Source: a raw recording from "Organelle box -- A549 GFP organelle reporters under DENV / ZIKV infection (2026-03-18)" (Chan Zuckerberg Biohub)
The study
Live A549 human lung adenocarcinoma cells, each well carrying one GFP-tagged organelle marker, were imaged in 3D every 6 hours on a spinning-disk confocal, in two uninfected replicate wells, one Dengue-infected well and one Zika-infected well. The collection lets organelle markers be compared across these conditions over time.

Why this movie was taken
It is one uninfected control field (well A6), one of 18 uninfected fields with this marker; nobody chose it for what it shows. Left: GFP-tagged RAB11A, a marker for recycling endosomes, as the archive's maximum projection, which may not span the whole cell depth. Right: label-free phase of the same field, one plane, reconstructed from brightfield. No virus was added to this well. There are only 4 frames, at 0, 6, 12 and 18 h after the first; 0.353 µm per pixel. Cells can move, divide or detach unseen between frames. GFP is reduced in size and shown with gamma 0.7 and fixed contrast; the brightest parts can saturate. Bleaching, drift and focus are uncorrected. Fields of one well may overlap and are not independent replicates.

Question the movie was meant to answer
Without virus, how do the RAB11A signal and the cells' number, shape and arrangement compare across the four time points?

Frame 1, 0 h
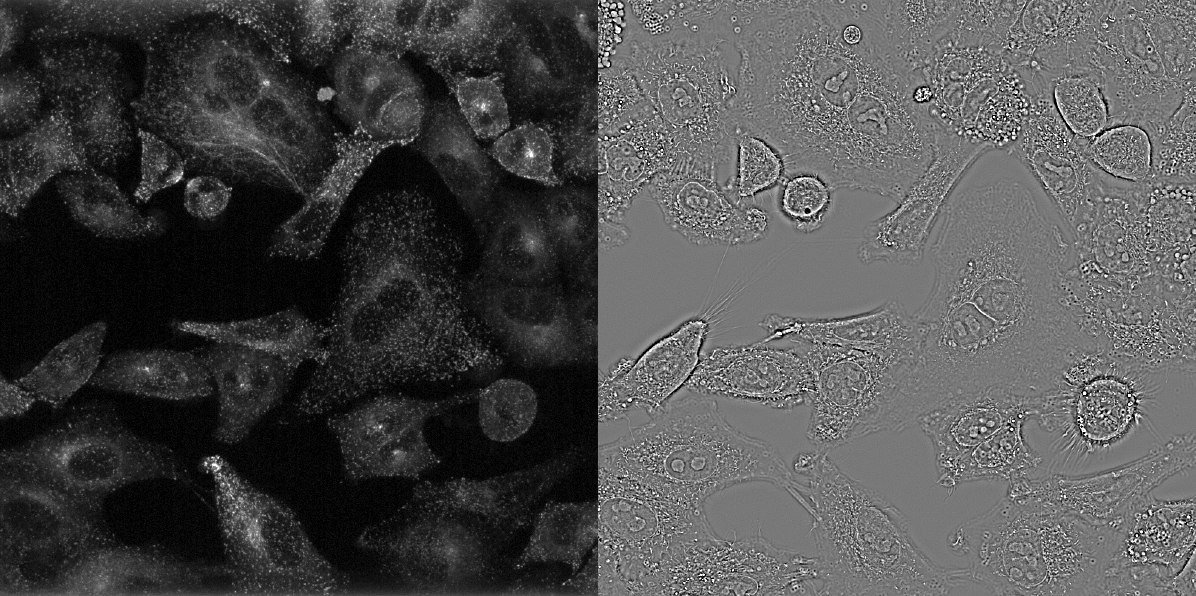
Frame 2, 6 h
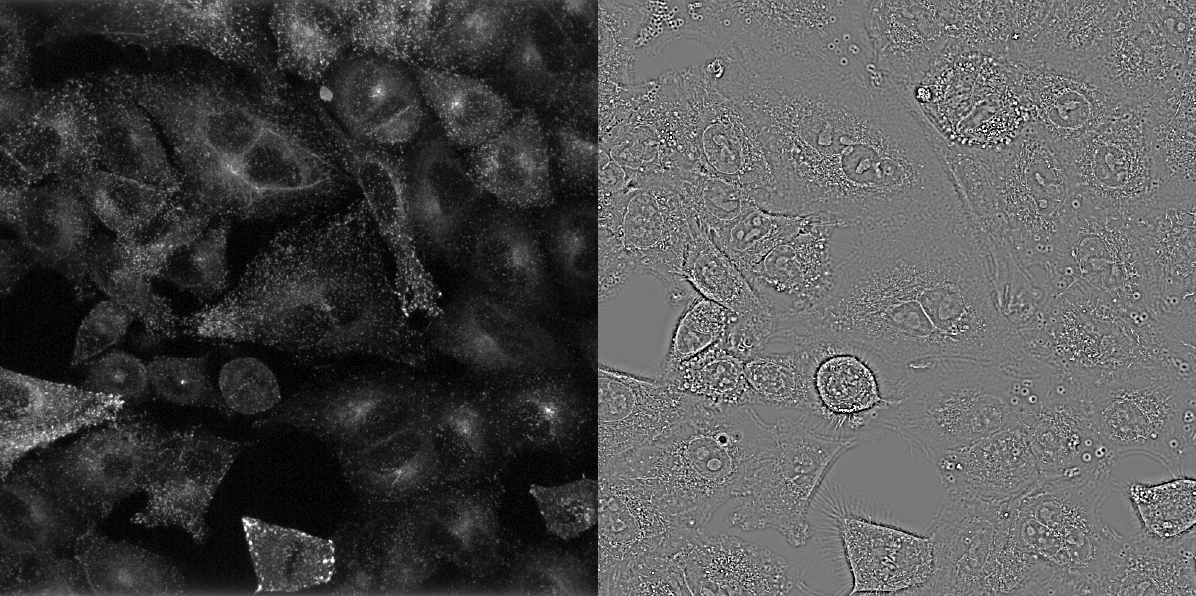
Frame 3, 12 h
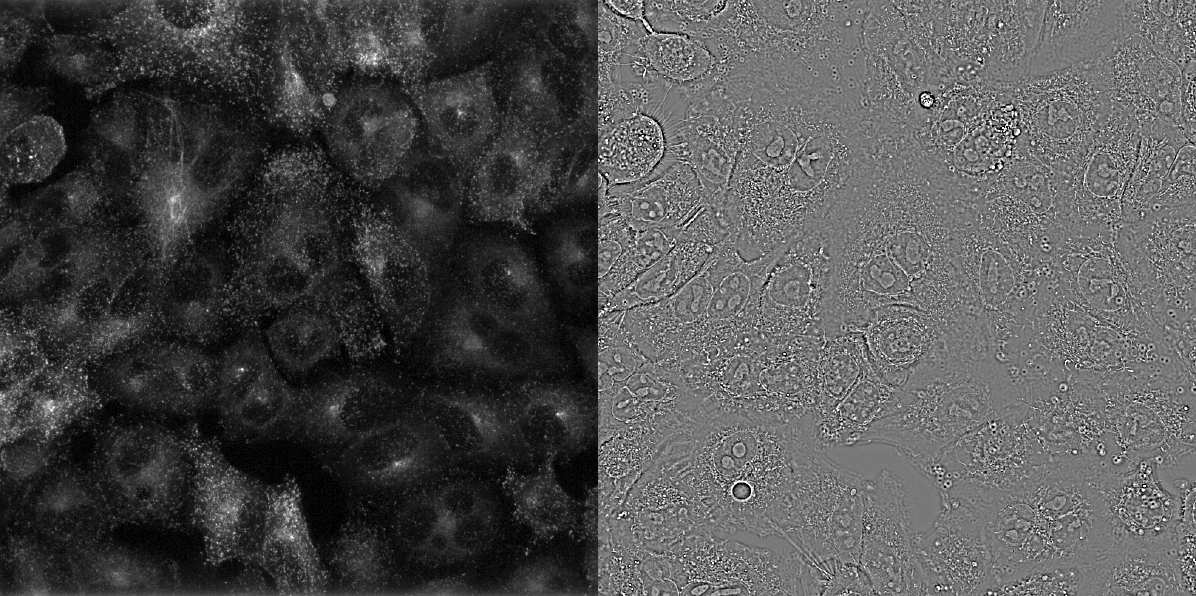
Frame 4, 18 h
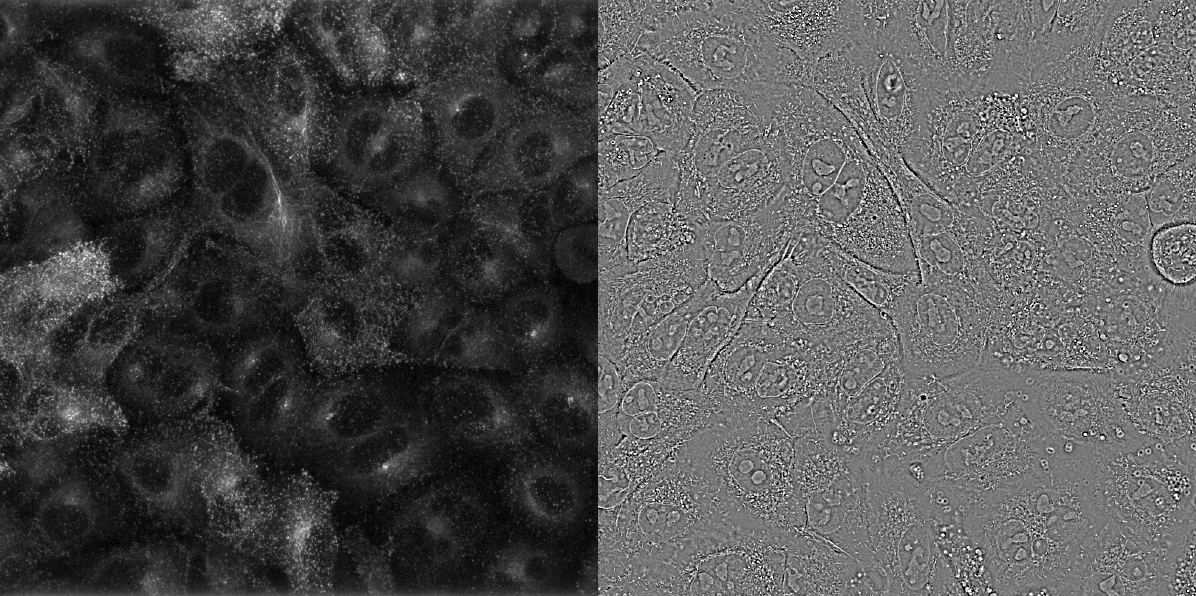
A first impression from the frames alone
RAB11A compartment reorganises from curved lines to an aster and then to a one-sided bundle in one large binucleate cell. The frames show long curved RAB11A lines beside the nuclei at 0 h, a focus with perinuclear threads at 6 h, a bright focus with radiating lines at 12 h, and a stretched bundle along one side of the nuclei ending in a fine spray at 18 h. Most neighbours show only puncta or a small focus. RAB11A carriers are known to run on microtubules and gather near centrosomes, so one inference is that this cell's several centrosomes clustered into a single aster that was then pulled sideways as the layer tightened. Alternatives are RAB11A tubulating because fission slowed, or unusually high expression making normal tubules visible.

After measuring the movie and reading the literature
One two-nucleus cell with shifting recycling-endosome lines
In an uninfected dish, one large lung cancer cell with two nuclei showed its recycling-endosome marker in thread-like lines in 4 of 4 snapshots over 18 hours, arranged differently each time, while most neighbouring cells showed mainly dots; what organises the threads was not tested.

What this movie cannot answer comes first. Nothing labels microtubules or centrosomes, there is no z-stack or drug, and frames are six hours apart, so the cause of the pattern is untested. The one test of the 'aster' went against it: lines around the focus were no more radial than around random points. Binucleate cells were not counted systematically.

What is seen concerns one cell. RAB11A marks recycling endosomes, mostly dots plus a hub near the nucleus in this dish. One large uninfected cell, recognised in 4 of 4 frames by two abutting nuclei with matching nucleoli, carries long lines each time. A filter demanding a continuous line of about 7 um scored its window 255, 346, 233 and 250 pixels, against a median of 60 and a 99.9th percentile of 211 in random windows from six movies. The largest random window reached 264, windows overlap and include neighbours, and the threshold was set after viewing; this is rarity within the sample, not a formal test. Two earlier filters failed to single out the cell.

The layout differs each time: curved lines and a separate spot at 0 h, a focus with perinuclear threads at 6 h, a bright loop with threads at 12 h, an aligned bundle on another side of the nuclei at 18 h. Four snapshots do not show a directed sequence. Projection could add apparent convergence, or the loop, but is unlikely to make lines in the same cell four times.

The likeliest cause, by inference, is membrane lying along microtubules near a centrosomal hub, re-posed as the cell moves. Slowed fission remains possible: dots fell from 9.7 to 6.0 per 1000 pixels, below the field at 12 and 18 h. High expression is less likely: brightness fell while lines persisted and many brighter cells are punctate, but that fall may be partly geometric and the cell was at the 99th percentile at 0 h.

Clustered centrosomes pulled sideways is weakly placed. Of three clearly multinucleate cells inspected, only this one has the array, two others being ambiguous, and at least two mononucleate cells show weaker lines. None of five other movies shows an equal four-frame array; three show weaker single-frame lines.

The record has no paper. The nearest work opened, PMC6946661, shows GFP-Rab11A moving mainly on microtubules in A549 cells. What remains new is an 18-hour record of one cell: a modest case of known biology.

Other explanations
1) Slowed fission giving long tubules: about 20%, and compatible with the main reading. For: lines continuous over several um; tubular recycling endosomes are known; spot density in the cell falls from 9.7 to 6.0 per 1000 px and at 12 and 18 h is below the field (7.8 vs 8.5; 6.0 vs 7.6). Against: at 0 and 6 h it is slightly above the field (9.7 vs 9.0; 9.0 vs 8.6). Needs a fission or cargo assay.
2) High expression revealing ordinary tubules: about 12%. For: the cell window is at the 99th and 96th brightness percentile at 0 and 6 h. Against: 83rd and 61st later, while lines persist; many brighter cells are punctate. Weakness: the fixed circle around the nuclei barely reaches the focus at 12 and 18 h and the percentile includes empty background, so part of the fall from 36 to 20 units may be geometric. No matched-expression test was made.
3) Cell borders or membrane folds: under 5% for 0, 6 and 12 h; at 18 h a phase border runs just right of the bundle, so a contribution is possible.
4) A different cell at some time: about 5-8%; nucleoli argue against.
5) Projection: a maximum projection can superimpose lines from different depths, create apparent convergence or the 12 h loop, and join rows of dots at different depths. It could therefore have produced part of the 'focus', 'aster' and 'bundle' differences; it is unlikely to have produced long lines in one cell in all four frames. Downsizing and gamma affect contrast only modestly. No averaging was used.

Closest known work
Nearest: PMC6946661 (opened by keyword passages): live A549 cells stably expressing GFP-Rab11A; Rab11A moves predominantly on microtubules. Same cell line and protein; differs in seconds-scale tracking of puncta. Left as new: only an 18-hour, four-snapshot record of a line array changing layout in one binucleate cell.
PMC7948492 (opened, passages): tubular recycling endosomes, Rab10/KIF13 proposed to pull membranes along microtubules; HeLa, other markers.
PMC12830379 (opened, passages): RAB11A clusters at perinuclear MTOCs in osimertinib-resistant or CAMSAP3-depleted H1975 cells; fixed, perturbed.
PMC3310825 (opened, passages): Rab11-FIP3 on pericentrosomal recycling endosomes; some mutants raise binucleate frequency; no such lines in the passages read.
PMC9262236 (opened, passages) and PMC10695400 (opened, passages): Rab11 endosomes use microtubules in virus-infected cells.
PMC5179261 (opened with find words, no match; known from abstract): endosomal tubulation after spastin loss. Not opened, abstract only: PMC8933627, PMC5287111.

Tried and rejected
Locally normalised ridge filter: missed most of the target's visible lines, failed positive control. Simple oriented ridge filter: ranked puncta and edges first and did not place the target among its top windows. Phase correlation for drift: unreliable with moving cells. Radial-orientation test: no support for an aster. Literature search for RAB11 in binucleate cells: no direct report. Not done: a systematic or blinded count of binucleate and mononucleate cells with lines, a matched-expression comparison, and cell-level segmentation; no calls remained for them.

